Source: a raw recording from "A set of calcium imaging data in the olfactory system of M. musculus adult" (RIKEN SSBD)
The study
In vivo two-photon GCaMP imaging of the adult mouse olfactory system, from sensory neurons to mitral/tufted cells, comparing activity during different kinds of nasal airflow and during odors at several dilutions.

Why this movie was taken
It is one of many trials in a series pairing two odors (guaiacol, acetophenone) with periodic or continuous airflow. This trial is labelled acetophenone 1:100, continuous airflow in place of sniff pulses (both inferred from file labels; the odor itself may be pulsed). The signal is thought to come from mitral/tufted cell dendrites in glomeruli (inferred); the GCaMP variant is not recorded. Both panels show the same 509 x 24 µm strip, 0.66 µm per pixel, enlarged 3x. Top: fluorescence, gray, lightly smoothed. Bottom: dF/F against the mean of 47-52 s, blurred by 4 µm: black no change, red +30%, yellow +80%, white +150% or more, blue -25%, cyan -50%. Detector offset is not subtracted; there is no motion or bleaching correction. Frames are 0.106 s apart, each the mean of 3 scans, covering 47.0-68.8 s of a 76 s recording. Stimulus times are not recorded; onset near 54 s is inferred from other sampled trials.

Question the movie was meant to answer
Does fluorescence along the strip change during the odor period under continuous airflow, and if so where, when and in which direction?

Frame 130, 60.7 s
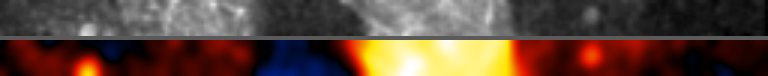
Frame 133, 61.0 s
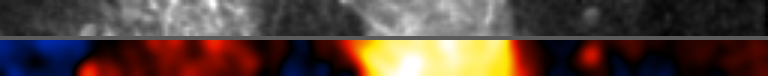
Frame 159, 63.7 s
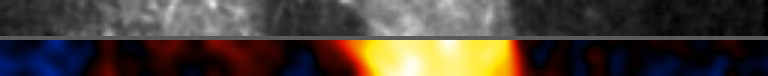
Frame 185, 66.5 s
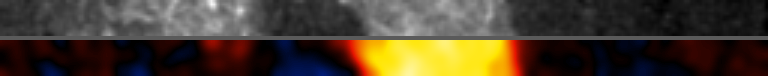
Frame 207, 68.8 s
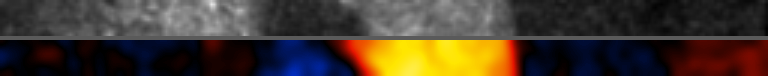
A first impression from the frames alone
One glomerulus stays active for more than 8 s after the bursts stop, without their rhythm. Seen: the last burst in the neighbours is at 60.1 s. This glomerulus then falls only from about +120% to +75% by 68.8 s, keeps sharp borders, and loses its 0.6 s ripple. Inference: a probable cell body in the next glomerulus clears within about 2 s, so GCaMP decay alone fits poorly. Residual odor at high-affinity receptors, persistent glutamate release or self-sustained dendritic firing remain. The notes report the same habit in companion trials, so it may be a property of this glomerulus. Smooth decay after pulsatile drive suggests a switch from phasic to tonic input.

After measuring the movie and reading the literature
One glomerulus keeps responding after the odor stops
In one mouse's olfactory bulb, a single odor-processing unit stayed brightly lit for at least 8 seconds after the apparent end of the odor in 5 of 5 trials, and in both trials with rhythmic airflow the leftover signal followed each puff of air almost half a cycle later than before; the cause was not tested.

What could not be tested comes first. Odor end, odor concentration, airflow and sensory input were not recorded, there is one strip from apparently one mouse, and the source paper could not be read. The cause of what follows is inference.

A glomerulus is where sensory axons of one receptor type meet the dendrites of mitral and tufted cells. Here one glomerulus stays active after its right-hand neighbour stops. At 61 s the neighbour is at baseline; this one is at about 122% dF/F and still at 78% by 68.9 s. It keeps its structure, does not move and is not saturated in the tail. Averaging and blurring cannot make such a signal. The long tail is present in 5 of 5 trials. It is not this glomerulus's habit alone: with guaiacol 1:1000 the neighbour also outlasts the bursts in 3 of 3 trials.

Indicator decay alone fits poorly. In the same glomerulus dF falls 63% in 0.32 s after an early burst, although late falls are smaller, 26%. In 2 of 2 guaiacol continuous trials the neighbour dips and climbs again, which passive decay cannot do; the slow glomerulus itself shows no clear rebound.

A phasic-to-tonic switch is not supported. In 3 of 3 continuous trials the 0.6 s rhythm appears only during the odor bursts; in 2 of 2 periodic trials, where sniffs continue, the tail keeps a rhythm.

That rhythm is the less ordinary part. In both periodic trials it sits in the half-cycle opposite to its earlier timing: 22 of 22 overlapping windows after odor, 0 of 22 before, 0 of 14 during. In 140 the left, bright and right-hand regions keep time, so the airflow clock did not slip; in 143 the left and bright regions are nearly silent early in the tail, so that check is only late. The lingering neighbour in 143 keeps its odor-period phase, and a patch in 140 that rises after odor also takes an opposite phase. The shift is thus neither general to tails nor exclusive to this glomerulus.

My best explanation is leftover odor on a sensitive or slowly released receptor (about 60%), then circuit-made persistence (about 25%). Against the first, periodic flow did not shorten the acetophenone tail (99% against 78% at 68-69 s), and odor is confounded with dilution.

The nearest opened paper, PMC8059884, already reports slow post-odor tails of glutamate input that depend on glomerulus and odor; PMC13066794 reports persistent post-odor mitral/tufted activity. The tail is a new case of a known kind. Only the phase shift was not found in print. To decide: image receptor axons in this glomerulus with an odor sensor, and vary clean-air sniff timing after odor.

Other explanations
Circuit-made persistence (mitral/tufted or external tufted self-sustained firing, recurrent glutamate): about 25%. For: slow start in guaiacol trials; the shift could be sniff-driven inhibition interrupting tonic firing; the lingering right-hand neighbour does not shift. Against: odor dependence, a second glomerulus joining with guaiacol; neither excludes it. Input was not imaged.
GCaMP decay after a big response: about 5%. Against: in 138 dF in this glomerulus falls 63% in 0.32 s after an early burst; the neighbour reaches a similar peak and clears by 61 s; the Per tail follows each sniff. For: falls late in the odor period are smaller (26% in 138, 35% in 140), and guaiacol falls in this region are slower. Indicator saturation could flatten the start of the tail.
Slow receptor/transduction shut-off without free odor: a subtype of the leading explanation; not separable.
Slow odor delivery from tubing: about 8%. Large neighbour responses clear within 1 s with acetophenone, but a more sensitive receptor could see a trace.
Motion, focus, bleaching, bleed-through: under 2%. Shifts at most 0.45 display px in all movies; 5 of 5 trials; ripple has one phase across the region, opposite to that of the bright region.
Phasic-to-tonic switch of the cells (first reader): not supported by ripple loss, because ripple exists only during pulsing in Con trials.

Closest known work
NEAREST OPENED: PMC8059884, glutamate imaging on mouse mitral/tufted dendrites: 'prolonged increases that returned slowly to baseline after odorant offset', varying by glomerulus and odor, loss of inhalation coupling at higher concentration, and possible odor sorption/clearance differences. Same: slow tail specific to glomerulus and odor. Left as new: only the half-cycle shift of the tail's sniff rhythm, not found in the passages read.
PMC13066794 (opened): mouse glomerular mitral/tufted GCaMP6f, persistent post-odor activity; stresses OFF responses anticorrelated with ON, whereas this glomerulus is on in both.
PMC4735300 (opened): Drosophila receptor-specific prolonged tonic responses after odor, arguing against residual odor; different animal.
PMC6597857 (opened): prolonged mitral responses to one inhalation, often longer than the 4 s between sniffs.
PMC3761593, Patterson 2013 'odor afterimage' (attempted, a check, not open); Matsumoto 2009 'odor-induced persistent discharge of mitral cells' (title only, reference list).
PMC6768483, PMC3027679, PMC9352350 (opened): no matching result in passages read.

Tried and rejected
Passive indicator decay as sole cause. Drift, saturation, repeated frames. Bleed-through from neighbours. Fixed motion-driven brightness change: it should give the same phase before odor, but the phase moved. Threshold edge tracking was not informative, because edge position follows brightness. One-frame cross-correlation lags were too coarse; replaced by sine fits on a common clock and a per-window count. Choosing 1.667 or 1.6725 Hz changes the shift by up to about 65 ms, not the 22 of 22 count. Windows overlap by half, so about 11 are independent, in two trials. Faster clearance by periodic flow: seen for guaiacol, opposite for acetophenone, so not claimed. 'Nearby regions all keep their phase' was too wide and is withdrawn: in 140 left, bright and right-hand regions keep it, the left-adjacent patch does not; in 143 the bright and left regions are nearly silent until about 65 s, so they test the clock only late.

